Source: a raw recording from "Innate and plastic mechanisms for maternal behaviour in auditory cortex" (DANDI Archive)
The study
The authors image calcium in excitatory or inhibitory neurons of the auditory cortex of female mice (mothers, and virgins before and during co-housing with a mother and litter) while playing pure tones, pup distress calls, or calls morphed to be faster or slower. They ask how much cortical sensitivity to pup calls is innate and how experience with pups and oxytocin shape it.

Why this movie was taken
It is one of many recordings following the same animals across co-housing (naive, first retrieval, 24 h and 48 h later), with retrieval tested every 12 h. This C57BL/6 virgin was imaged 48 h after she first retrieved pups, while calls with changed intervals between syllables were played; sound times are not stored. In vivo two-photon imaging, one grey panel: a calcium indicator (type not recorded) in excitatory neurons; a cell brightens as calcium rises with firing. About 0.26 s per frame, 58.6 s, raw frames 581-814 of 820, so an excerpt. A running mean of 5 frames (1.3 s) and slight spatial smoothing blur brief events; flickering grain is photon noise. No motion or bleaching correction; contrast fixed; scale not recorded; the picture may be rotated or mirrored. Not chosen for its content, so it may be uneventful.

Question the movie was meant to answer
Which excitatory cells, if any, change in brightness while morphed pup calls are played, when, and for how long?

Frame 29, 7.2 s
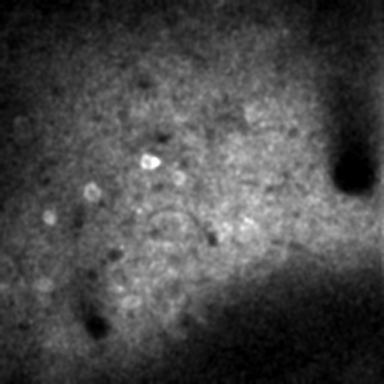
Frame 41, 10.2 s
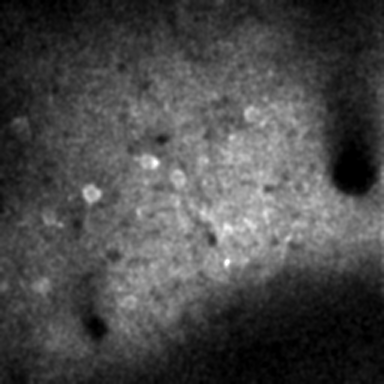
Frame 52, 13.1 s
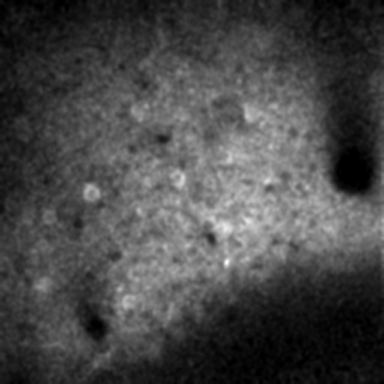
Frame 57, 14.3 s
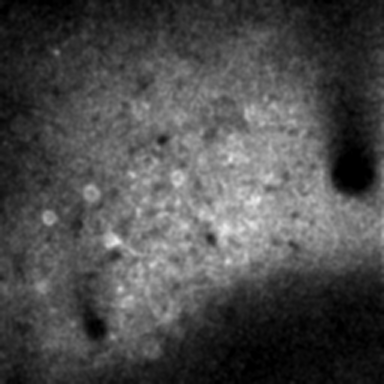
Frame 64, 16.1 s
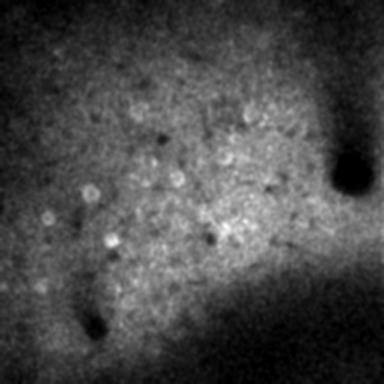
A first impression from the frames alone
One excitatory neuron fires about every 10 s through the whole excerpt. Seen: by the notes and sheets this cell has bouts peaking near 8, 18, 28, 39, 49 and from about 56-58 s (last one unfinished), so peaks fall about 9-11 s apart. Their size varies: clipped first, weaker second, strong third, then weak. The notes count bouts but never mention the spacing. Inference: a fixed trial schedule of morphed calls with an unreliable or adapting response would give this, as would a slow internal rhythm (arousal, slow cortical oscillation) or chance. It is the strongest hint in the movie of a tie to sound, but six weak-to-strong events with blurred onsets are few.

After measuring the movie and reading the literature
Neuron's ten-second beat may follow sound schedule
One of 42 active spots in the auditory cortex of a mouse that had learned to retrieve pups brightens about every ten seconds, and one of 53 in a second mouse does so on the same 40-frame grid, so the beat is probably the sound schedule, although sound times are not stored and this could not be tested directly.

What could not be tested comes first. Sound times are not stored, the source's Methods could not be opened, and about 590 raw frames were not available. The cause of the beat is therefore inferred.

What is seen is solid but narrow: one cell of 42 ROIs, in a virgin mouse 48 h after she first retrieved pups, brightens about every ten seconds. Five bouts are complete and a sixth is unfinished. Complete-bout centres are 9.5-11.0 s apart. The trace repeats at 40 and 79 frames, and a test that shifts each trial at random gives p=0.00005, about 0.002 after correction for the cells screened. The large clipped first bout is not needed. Motion stays within a pixel, no frames repeat, and neuropil lacks the period. Averaging over five frames cannot create a 40-frame beat, though it blurs onsets by up to two frames, and six cycles are few.

What might set the beat? Six of six bouts begin 1-7 frames after a multiple of 40 raw frames. In another mouse hearing tempo-morphed calls, one of 53 ROIs rises within a frame of five of five such marks (about 0.003 corrected). A second there rises clearly at two of five and fails correction. In the original mouse a day earlier, a spot rises at three of five marks, with uncorrected p=0.017 and unproven identity. Over all six movies, 5 of 319 ROIs pass p<0.003 at 40 frames, against 0 to 2 at ten other periods.

Several measurements count against a common clock. At p<0.01 the count is 6 of 319 at 40 frames and 5 at 38, 39 and 41. Pooled activity shows no 40-frame clock, and automatic events do not gather after the marks, though that detector misses most of this cell's own bouts. Some cells in the second mouse lock at another phase, and this cell starts about six frames later in the cycle than the clear cell there.

I hold a trial schedule of about 10.24 s at 75%. An internal rhythm and chance remain real rivals. Nothing here shows that the call, and not another event in each trial, drives the cell, or that its late, uneven response means anything about tempo. The claim covers this cell and one in a second mouse, not auditory cortex generally. The nearest paper I opened, PMC11538960, already images single auditory-cortex cells to syllables at a fixed interval; what is left is a possible way to recover missing trial times, itself still to be checked against logs.

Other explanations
1. Intrinsic infra-slow, arousal or vasomotor rhythm near 0.1 Hz: about 0.13. For: only one cell of 42 clear, variable lag, different phase from NV54, no pooled clock. Against: neuropil lacks it; 40 is the most favoured of 11 periods tested, with one corrected case in another animal.
2. Chance spacing of spontaneous bouts: about 0.10. For: six bouts, cell chosen after looking, p<0.01 counts hardly favour 40. Against: corrected p about 0.002 here and 0.003 in NV54.
3. Motion, focus, averaging or display artefact: about 0.02. Against: shifts within 1 px, no repeated frames, lobe and ring agree, neuropil flat at this period.
4. Another event in each trial (equipment noise, light, movement at sound onset): cannot be separated from the call; counted inside the 0.75.

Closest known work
Nearest opened: PMC11538960 (passages): two-photon imaging at 4 Hz of single auditory-cortex cells with mouse syllables at a fixed 5 s interval. Same kind of trial-paced response; differs in age (P12-21), adult male calls and interval. Left as new: only this cell's timing and the suggested 40-frame grid in this archive, not a biological principle.
PMC5830453 (opened, passages): sparse cortical sound responses; cites more reliable pup-call responses in mothers; patch recordings.
PMC8387235 (opened, passages): pup-call responses rise in co-housed virgins; tetrodes and photometry, no imaged trials of single cells.
PMC13321355 (opened, passages): brain-wide pup-call responses; passages read show no single-cell trial timing.
PMC7677212: source, could not be opened.
Abstract only: PMC10781645 (ultraslow entorhinal oscillations, slower and elsewhere); PMC13725235, PMC8057817, PMC8673837 (offset responses).

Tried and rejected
Negative or contrary: pooled onset spectra and folding at 12-61 frames gave no 40-frame clock in any movie; event histograms modulo 40 were not concentrated after the mark; p<0.01 counts by period were 2, 2, 0, 4, 5, 5, 6, 5, 3, 4, 4 for 30, 32, 34, 36, 38, 39, 40, 41, 42, 44, 46 frames. In rec_15980939, 0 of 46 ROIs passed p<0.01 at 40 frames. In rec_15980762, 0 of 99 passed at 40 in a check and 1 in a check. In this movie a second ROI (334,186) passed p<0.01 in a check, peaking 20 frames after the mark; only one passed in a check.
Set aside: NV54 (138,314) and (103,172) lock 28-29 frames after the mark, and the first is dominated by late bouts. The mother's ROI (239,100) has grid phase 1 but fails correction. Pooled peaks at 7.9 s (tones) and 6.8 s (NV54) exceed the 95% limit and were not pursued.
The 24 h spot is 3-4 px from this cell's registered lobe, but is smaller and beside a different-looking ring: identity not shown.
Averaging: a 5-frame mean cannot make a 40-frame period, but it moves apparent onsets up to 2 frames early and can merge events; clipping flattens the first bout only; an excerpt of six cycles limits any claim of regularity.

